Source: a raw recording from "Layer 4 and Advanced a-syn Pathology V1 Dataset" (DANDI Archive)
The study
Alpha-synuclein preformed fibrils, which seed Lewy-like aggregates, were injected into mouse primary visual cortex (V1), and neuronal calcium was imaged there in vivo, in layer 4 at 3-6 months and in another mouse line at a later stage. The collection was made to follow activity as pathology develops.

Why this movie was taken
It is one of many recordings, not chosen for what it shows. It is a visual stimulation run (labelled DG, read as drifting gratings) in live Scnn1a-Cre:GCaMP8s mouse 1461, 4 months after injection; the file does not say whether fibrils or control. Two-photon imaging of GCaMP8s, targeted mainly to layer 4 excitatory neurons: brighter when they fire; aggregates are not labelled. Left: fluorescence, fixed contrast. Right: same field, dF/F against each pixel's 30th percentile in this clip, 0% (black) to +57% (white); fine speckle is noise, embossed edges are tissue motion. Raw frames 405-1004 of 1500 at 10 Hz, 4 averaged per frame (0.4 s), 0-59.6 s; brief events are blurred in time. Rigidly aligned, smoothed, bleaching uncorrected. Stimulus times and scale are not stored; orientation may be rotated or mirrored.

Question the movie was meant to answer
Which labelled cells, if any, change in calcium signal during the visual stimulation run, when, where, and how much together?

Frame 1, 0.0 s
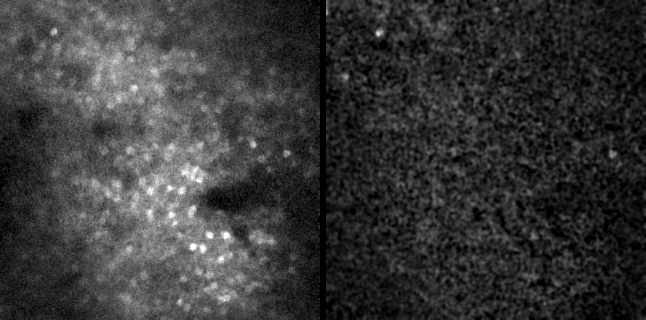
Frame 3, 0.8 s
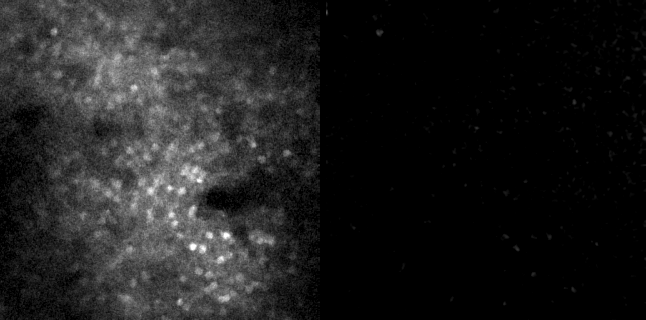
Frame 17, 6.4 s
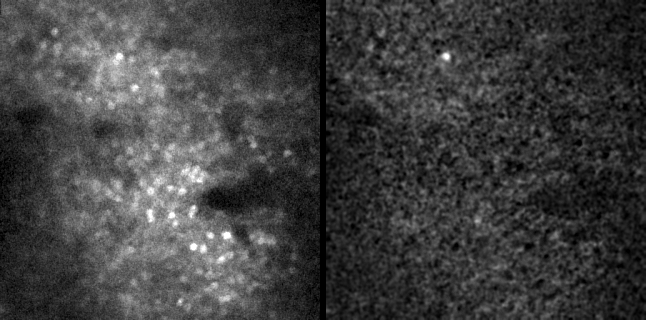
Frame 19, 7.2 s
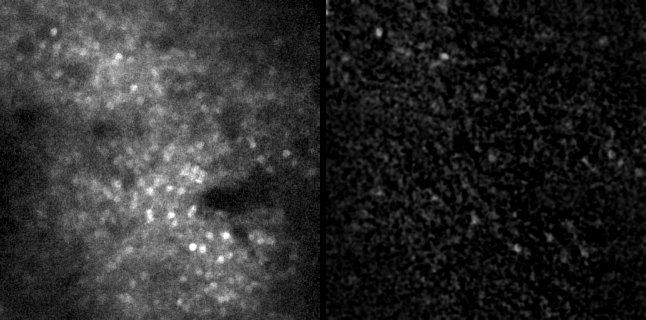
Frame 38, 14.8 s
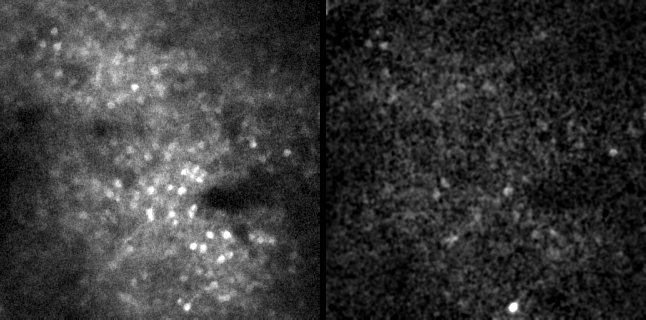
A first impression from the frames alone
Two scattered sets of neurons appear to trade dominance over tens of seconds. Frames: the corner neuron and the outer neuron of the beyond-gap pair are repeatedly active from 0 to about 19 s and again from about 49 s. In between (about 21-44 s) the outer-cluster and near-margin neurons dominate, and the beyond-gap pair is mostly quiet. The first change falls close to the tissue movement at 20.4 s. The notes follow these cells one by one but do not describe a field-level switch. Inference: a slow change of ensemble or brain state, a block of different stimuli, or a small axial shift that favours different somata. The swap is not strict: the corner and outer-cluster neurons are both up at 13.6 and 33.6-35.6 s.

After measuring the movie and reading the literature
Scattered neurons co-activate; a swap is unproven
In one mouse's visual cortex two or three scattered neurons brightened together for about 20 seconds and again once in a run without stimuli, but the idea that they trade places with a second set was absent from that second run, and a small local tissue tilt is not ruled out.

The claimed trade between two sets fails its one repeat test (0 of 1 movie), and one motion check in the main clip also went against the co-active set. What is seen is narrower. Four named cells show the slow pattern: corner and outer beyond-gap cells are brighter before 19 s and after 49 s, outer-cluster and near-margin cells between 21 and 44 s, by 15-50% against noise of 3-6%. The inner beyond-gap cell does not, the corner cell is strongly active at 33-37 s, and the outer-cluster cell starts at 12 s. There is no common switch time.

Across the field, 7 of 53 cells follow the pattern, 5 up (p=0.046) and 2 down (p=0.45). Positive slow correlations exceed chance; strong negative ones do not (3.9% against 4.1%). The groups' r=-0.70 has p=0.02-0.05 before correction for choice by eye, and the named quartet scores below the best found in shifted data, though such quartets are more numerous than chance (p=0.01).

The spontaneous run of this mouse is the same field. Opposition is absent there (r=+0.07). The outer-cluster and near-margin pair, chosen by the reader from the first movie, is co-active again, once, at 52-58 s: r=0.84, matched by 0.5% of distant pairs (shift p=0.02). The far-left cell joins, but I chose it. Correlations among 95 cells are weakly conserved between runs (Mantel 0.17, p=0.0005).

Tissue motion is not closed. Inactive structure is stable overall (0.982-0.985) and rises are abrupt and staggered. Yet removing components of supposedly static tissue from the top strip abolishes the set's correlation in the main clip, beyond what shifted components do. Local tilt or unsegmented active tissue would both do this. In the spontaneous run the correlation survives the same removal.

Averaging and baseline choice cannot make 20 s changes in the fluorescence panel; showing only 60 of 150 s can make slow traces look opposed. Stimuli, running, pupil and depth were not available, so cause and mechanism are untested, and no link to alpha-synuclein can be made because this mouse's injection is unknown.

The record reports none of this and no source paper was found. Ensembles shared between spontaneous and evoked activity are known (PMC8376248). What is left is one possible layer 4 example, a pair or trio in two clips.

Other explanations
1. Local axial shift or tilt near the top (about 20%, alone or with activity). For: a check result above; first static components of the top strip follow B (r 0.72-0.80 in size, shift null 95% 0.77-0.79); B-on minus B-off static map resembles that of the spontaneous run (0.385, null 95% 0.354). Against: no general refocus (12-frame static means pre-mid 0.984, pre-post 0.985, mid-post 0.982); only the 20.4 s frame dips in match (0.91 vs 0.94); rises are abrupt and staggered (12.0, 17.6, 21.6; 23.2; 38.4 s); in the spontaneous run B does not follow the first static component (0.01). Unsegmented active cells would give the same result as tilt.
2. Block of different stimuli (about 15%). For: grating run. Against: B pair also co-activates in the spontaneous run. Needs stimulus times; untested.
3. Genuine slow switch between two opposed sets (about 10%). For: r=-0.70, p 0.02-0.05 uncorrected; 5 ROIs up (p=0.046); quartet count p=0.01. Against: 7 of 53 ROIs, no excess of negative pairs, 0 of 1 repeat, no common switch time.
4. Processing or excerpting. Averaging 4 frames blurs times within 0.4 s but cannot create 20 s changes. The dF/F baseline cannot, because traces come from the fluorescence panel with ring subtraction. Bleaching is uncorrected but would not rise and return; a field dip at 24-30 s does not explain opposite signs. Rigid alignment leaves tilt uncorrected. Taking 60 of 150 s does matter: with so few slow cycles, apparent opposition arises easily, and whether it recurs is not visible.

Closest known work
Nearest: PMC8376248 (opened), long-term stability of cortical ensembles. Same: ensembles in mouse visual cortex active in spontaneous runs are also active in evoked runs. Differs: layer 2/3, many repeats, followed for weeks. Left as new: at most one layer 4 pair or trio, seen in two clips.
PMC11015011 (opened), onsembles and offsembles: neurons inactivated while others are activated, nearest to 'trading'; differs in time (maximum at 0.4-0.45 s, stimulus-linked).
PMC5030095 (opened), locomotion and V1 including layer 4: a possible state mechanism; no set-against-set switch in the passages read.
PMC8643497 (opened), striatal fibril injection: raised whisking-associated correlations in layer 2/3 somatosensory cortex at 9 months; other area, layer and stage, and this mouse's injection is unknown.
PMC11934222 (not opened; abstract): anticorrelated minority in nonREM sleep, rat frontal cortex.

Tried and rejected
Field-wide switch: population vectors pre-post r=-0.03 against null mean -0.21, p=0.06; not established. Whole-field refocus at 20.4 s: not supported. Proximity as the cause of conserved correlations: rejected (0.172 after distance). Removing top-strip components: came out against set B in the main clip, and is specific, since time-shifted or bottom-of-field components do not do it; in the spontaneous run B survives. Wider B group (134,28; 7,98; 13,38) was found by seeding on B in both movies, so it is descriptive only. A check and part of a check failed on code errors; rerun in checks.

